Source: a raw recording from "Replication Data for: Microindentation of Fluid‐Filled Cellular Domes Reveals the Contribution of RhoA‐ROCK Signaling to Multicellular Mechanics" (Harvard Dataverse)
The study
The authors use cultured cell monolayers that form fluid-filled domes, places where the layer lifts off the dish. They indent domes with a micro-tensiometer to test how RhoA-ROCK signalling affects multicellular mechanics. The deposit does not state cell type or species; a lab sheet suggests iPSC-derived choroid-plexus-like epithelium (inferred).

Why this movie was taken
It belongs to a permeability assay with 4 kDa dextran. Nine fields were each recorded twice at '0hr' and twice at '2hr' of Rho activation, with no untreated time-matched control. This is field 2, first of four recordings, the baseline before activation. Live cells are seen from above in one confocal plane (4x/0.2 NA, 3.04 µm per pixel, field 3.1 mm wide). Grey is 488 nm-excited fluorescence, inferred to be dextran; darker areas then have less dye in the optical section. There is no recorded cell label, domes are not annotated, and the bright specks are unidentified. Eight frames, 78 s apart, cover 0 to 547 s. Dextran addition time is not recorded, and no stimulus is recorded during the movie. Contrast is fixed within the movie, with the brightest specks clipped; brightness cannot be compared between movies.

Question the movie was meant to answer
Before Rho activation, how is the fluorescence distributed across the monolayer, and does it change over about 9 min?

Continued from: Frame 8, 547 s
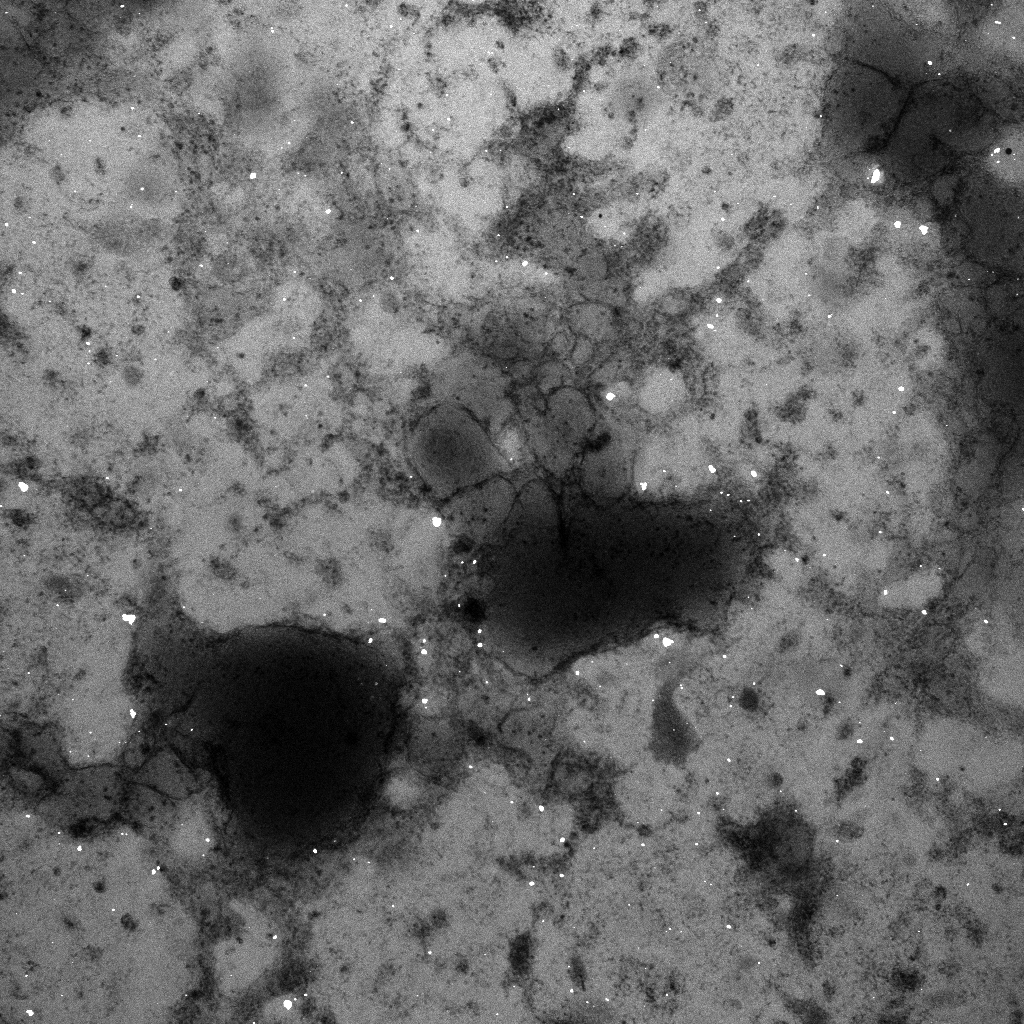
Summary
A cultured epithelial sheet, possibly choroid-plexus-like, probably separates tracer-rich medium from fluid trapped beneath it. In doming epithelia, ion pumping draws water to the basal side, tight junctions limit back-leak, and RhoA–ROCK-driven actomyosin tension helps balance the trapped pressure. Choroid plexus in the body carries its Na,K-ATPase apically instead (PMC7915972), so the inferred identity and the doming do not fit simply. None of these molecular activities is seen directly here.

From 0 to 547 s, the sheet kept two large compartments, about 0.5–0.85 mm across, and a smaller round one beside the dome nearer the middle poor in signal. The large ones kept their areas within about 1%, and rims, shading and adjoining folds showed no visible swelling, collapse or contraction. If these are fluid-filled domes and the signal is dextran, a continuous barrier fits best, since free diffusion through a wide opening could have reached the centres by the end. Thick tissue displacing dye could look the same.

Above the sheet, the medium probably carried loose particles throughout. Most moved about 10–40 µm per 78 s (0.1–0.5 µm/s), over 80% of them toward the upper margin in every interval, with no slowing. A few large aggregates went faster, one reaching about 4 µm/s between 78 and 156 s. Others stayed fixed, probably stuck to cells.

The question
The movie partly answers it. Before Rho activation, the fluorescence is patchy: broad areas are rich in signal, the probable domes are poor, and cells or clusters probably make the granular dark areas. This pattern is present at 0 s and persists in all eight frames; mainly the loose particles move. The whole field brightens and dims by a few percent, as in other baseline fields, which is probably instrumental. Allowing for this, the dark centres gain less than 1% of the surrounding signal. No front advances into the large compartments, which argues against a wide breach if they contain fluid.

The movie does not measure permeability. Dye identity is inferred, its addition time is unknown, domes are unannotated, and slow leakage or a small hole may be invisible. It also cannot show any Rho effect, because nothing was activated here.

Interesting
1. The probable domes differ in signal: the two large ones are much darker than the smaller round one, which has a dark centre and paler rim throughout. Differences in height, leakiness or age could explain this. The contrast is clear but its cause uncertain; z-stacks with a membrane dye and a second, impermeant tracer could separate height from leak. Loose particles are also nearly absent from the two large ones, so they probably displace the medium itself at this depth.

2. Small round tracer-rich pockets, about 100–150 µm across, persist beside the lower large dome and near the central folds. They could be pits, gaps in the sheet or dye-filled cysts. Their persistence is clear, their nature a guess; ZO-1 and nuclear staining with z-stacks would show whether cells cover them.

3. A dark, round body, about 15–20 µm wide, wanders near the right margin throughout: it ends 391 s about 18 µm from its start, then shifts about 30 µm by 547 s while neighbouring folds stay put. A smaller dark body elsewhere stays fixed. The mobile one may be a loose or extruded cell, or a bubble. Its movement is clear, its nature is not; nuclear and viability dyes with faster imaging would test this.

